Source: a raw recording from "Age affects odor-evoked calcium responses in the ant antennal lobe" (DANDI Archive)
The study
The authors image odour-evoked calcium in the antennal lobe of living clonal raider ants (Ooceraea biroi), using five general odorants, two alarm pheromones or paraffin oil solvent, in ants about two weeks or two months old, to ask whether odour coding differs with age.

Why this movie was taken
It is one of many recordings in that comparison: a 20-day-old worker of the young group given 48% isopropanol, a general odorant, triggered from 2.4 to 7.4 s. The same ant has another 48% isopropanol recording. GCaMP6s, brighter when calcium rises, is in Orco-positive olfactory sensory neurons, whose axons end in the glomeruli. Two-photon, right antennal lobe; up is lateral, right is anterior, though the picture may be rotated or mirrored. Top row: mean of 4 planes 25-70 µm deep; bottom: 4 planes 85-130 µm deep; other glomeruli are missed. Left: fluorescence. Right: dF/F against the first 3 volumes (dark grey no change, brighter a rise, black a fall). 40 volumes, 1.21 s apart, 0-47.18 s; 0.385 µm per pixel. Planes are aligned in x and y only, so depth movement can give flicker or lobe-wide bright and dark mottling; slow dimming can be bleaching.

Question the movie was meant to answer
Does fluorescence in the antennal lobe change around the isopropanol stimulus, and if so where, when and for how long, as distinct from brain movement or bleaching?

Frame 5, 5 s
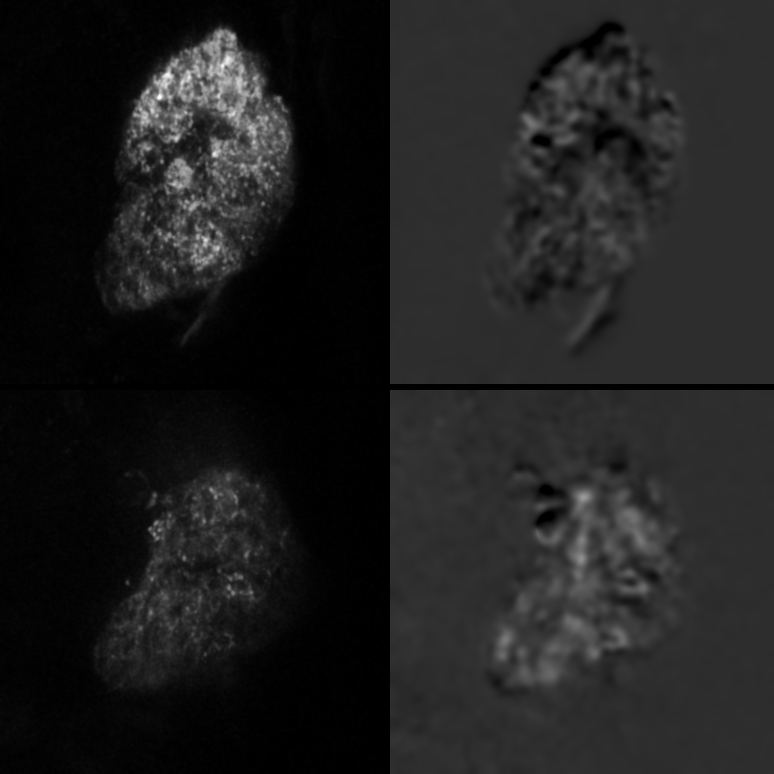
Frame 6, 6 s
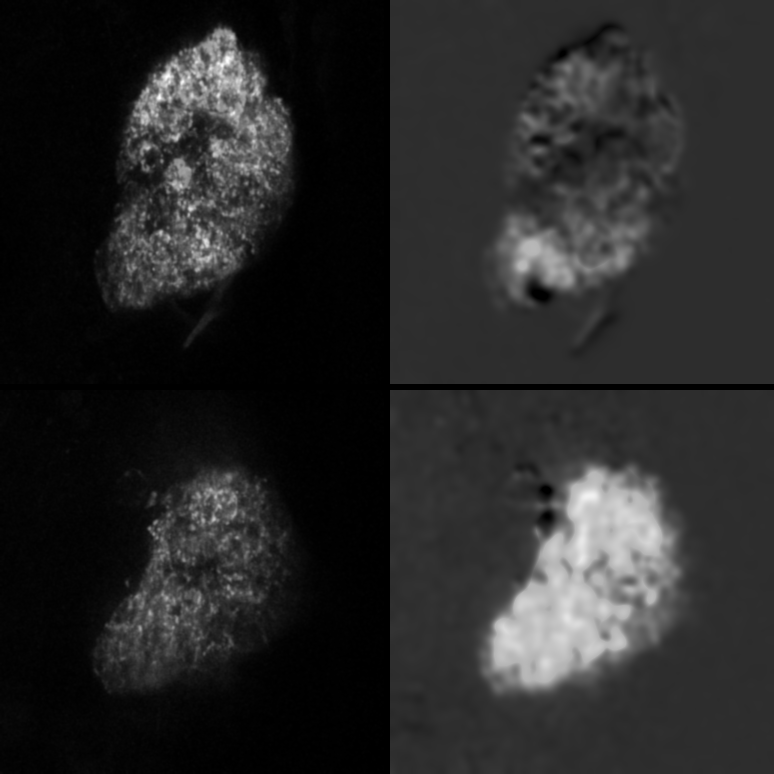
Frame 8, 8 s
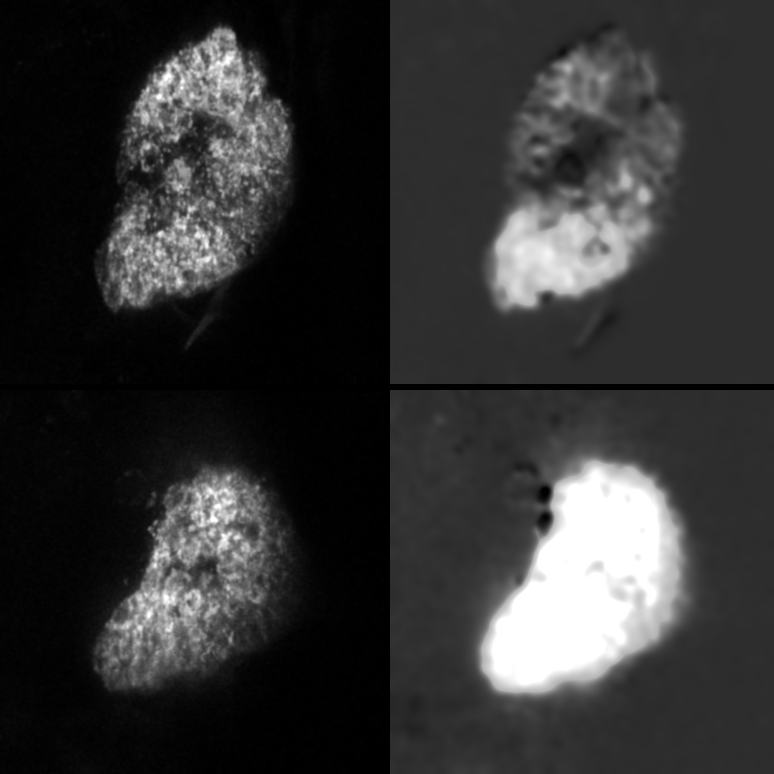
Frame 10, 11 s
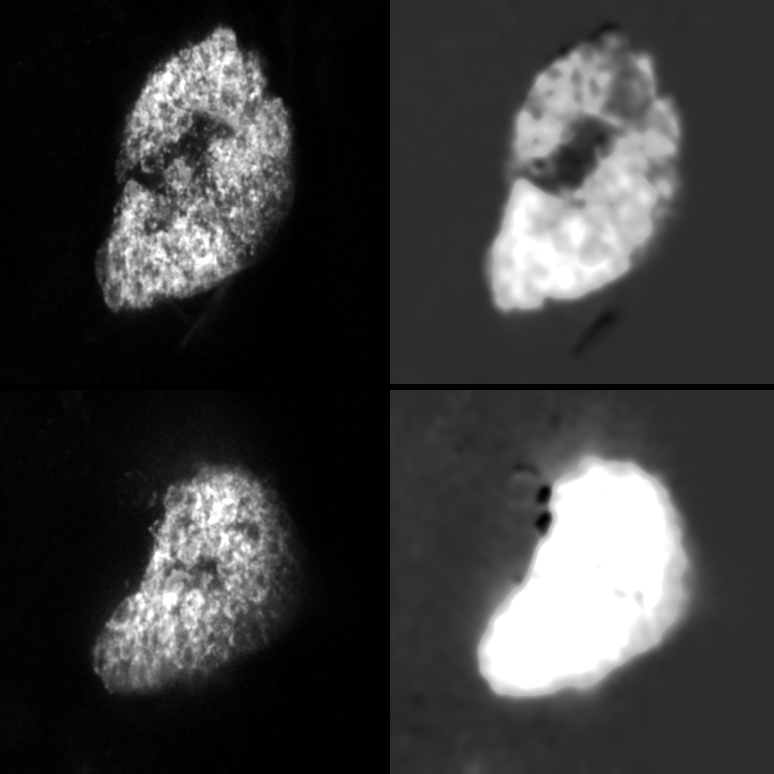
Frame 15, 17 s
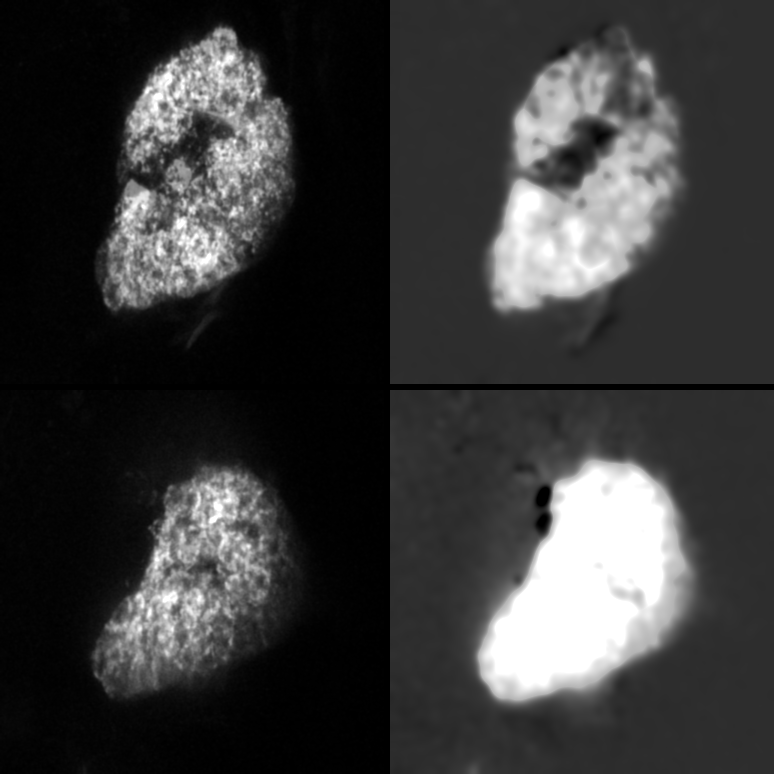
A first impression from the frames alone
A five-second odour triggers a lobe-wide calcium rise that keeps growing after offset and lasts tens of seconds. Frames: deep fluorescence starts up at 4.8 s, reaches about four times rest by 8 s, and peaks at five to six times rest near 11-13 s, after odour offset at 7.4 s. It is still about 1.3 times rest at 47 s. Established knowledge: GCaMP6s decay can prolong a signal but cannot keep it climbing, and sparse glomerular activation is reported for alarm pheromones in this species. Inference: terminals keep receiving calcium through a self-sustaining process such as prolonged depolarisation or potassium accumulation, or through lingering high-concentration odour. Deep tissue came to outshine the resting shallow lobe while both depths gained, so displacement cannot explain it. The notes report the same onset in this ant's other isopropanol and 3-hexanone recordings.

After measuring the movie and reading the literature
Odour response surges late and fades slowly
In a young ant given five seconds of concentrated alcohol vapour, calcium in the smell-sensing nerve endings rises across almost the whole odour centre, makes most of its gain in a second surge near or after the end of the odour pulse, and takes tens of seconds to fade.

First, what is missing: there is no odour trace at the antenna, no electrical or potassium recording and no solvent movie among those I could open. The cause of the late rise is therefore untested.

The observation itself is right. Deep-lobe fluorescence begins to rise at 4.8 s, is 2.7 times rest near the nominal end of the pulse, peaks at 5.7 times at 11-13 s and is still 1.34 times rest at 47 s. The shallow lobe doubles and returns to baseline. Two thirds to three quarters of the rise comes after 7.26 s. Saturation, lateral drift and gain are too small to explain it, although some depth motion remains.

The rise has two parts. Tested against a smoothly slowing rise with each movie's own noise, a second acceleration is present in 4 of 5 young recordings in shallow planes and in 3 of 5 in deep planes. Three of those four recordings come from one ant. In that ant the onset hardly moves, while the second rise comes at 8.5, 10.9 or 13-14 s. In one trial growth nearly stalls before restarting. Some weakly active shallow regions join late: 20 of 22 such patches in this movie, but 6 of 13, 14 of 21 and 2 of 4 in the others. One young recording has no second rise, and an old ant given another odour shows no response of this kind. My first patch-based test proved unspecific and was replaced. Averaging over four planes might blend early and late glomeruli into two steps.

Indicator decay cannot restart a rise, and a fixed valve fault would not shift by six seconds. I lean slightly to delayed collective excitation of sensory neurons (42%) over lingering or irregular vapour (40%). The main movie alone cannot decide: with the paper's 3 s delay, its surge could begin while odour is still there. The first reader's potassium idea is untested. A slow spreading front is disfavoured because the main deep step is simultaneous within a volume, whereas the locust front would need about two seconds.

The source paper already reports very broad responses to both odours in young but not old ants, and measures peaks in frames 9-14. That part is not new. I found no mention of the second rise or its variable delay. Prolonged sensory-axon calcium after odour is known in flies, later peaks in another ant's projection neurons, and synchronous spontaneous events in pupae of this species, by abstract. The deciding test is a photoionisation trace with antennal field potentials, across all trials and more ants.

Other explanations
1. Lingering or irregular odour at the antenna, about 40%. For: no concentration measurement found in the methods; trial-to-trial airflow could vary. Against: a variable 6 s delay with constant onset; in rec_16044790 shallow signal falls from 7.3 s with a 2.9 s constant, so odour could clear fast there, though in another recording and subject id.
2. Early and late glomeruli blended by averaging (see tried_and_rejected), about 10% for the two-step shape in single terminals. It would still leave late recruitment to explain.
3. Slow presynaptic calcium handling or indicator decay, under 5% for the surge, but likely a large part of the tail. It cannot restart a rise.
4. Slow travelling depolarisation, under 5%. A locust-like 2.4 mm/min front would take about 2 s across the lobe; the main deep step-time gradient was at most 0.0005 s/um, R2 0.00. Against this exclusion: sampling is 1.21 s, and isopropanol A deep had larger gradients (-0.028, -0.056 s/um), with R2 only 0.15.
5. Axial motion, under 3% as main cause: both depths gain, deep 5.7-fold.

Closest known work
Nearest: PMC11265976 (opened), the same data: broad responses in young ants, late peak window. Left as possibly new: the separate late surge and its variable delay.
PMC5960692 (opened, passages): fly ORN axons have prolonged post-odour calcium under PID-checked pulses; glomerulus-specific there, not a lobe-wide second surge.
PMC6581506 (opened, passages): fly ORN terminal calcium stays sustained while firing adapts, but during odour.
PMC2841603 (opened, passages): carpenter ant projection neurons can peak several hundred ms after the stimulus; other cell type, smaller delay.
PMC13733831 (abstract only available): same species and indicator; synchronous sawtooth OSN events in pupae, spontaneous.
PMC2137934 (opened, passages): locust potassium surges; no odour.
PMC6157317, PMC9940637 (not opened): over 100 neurons share a carpenter ant sensillum.
PMC10334690: not available.

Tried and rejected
Could processing make it? Alignment, 0.8 px smoothing and fixed contrast cannot create a multi-volume gain, and all 40 volumes are shown, so excerpting is not an issue. Averaging 4 planes 15 um apart, and my whole-lobe means, could merge early and late glomeruli into an apparent two-step trace; single-plane data were not available. dF/F panels were not used for measurements.
My first patch test (late step larger than the last in-odour step) is not specific: it also passes in 76% of deep patches of rec_16044790, which has no clear surge. I replaced it with the test in a check. A single-volume acceleration score was noisy.
Travelling front: all fits R2 of 0.20 or less. Fibre as gain reference: rejected, it fluctuates. Texture dipped near onset in rec_16044823 (0.65 and 0.58), so motion occurs there, before its surge.
Depth order of the surge not claimed, since planes in a volume are scanned in sequence.

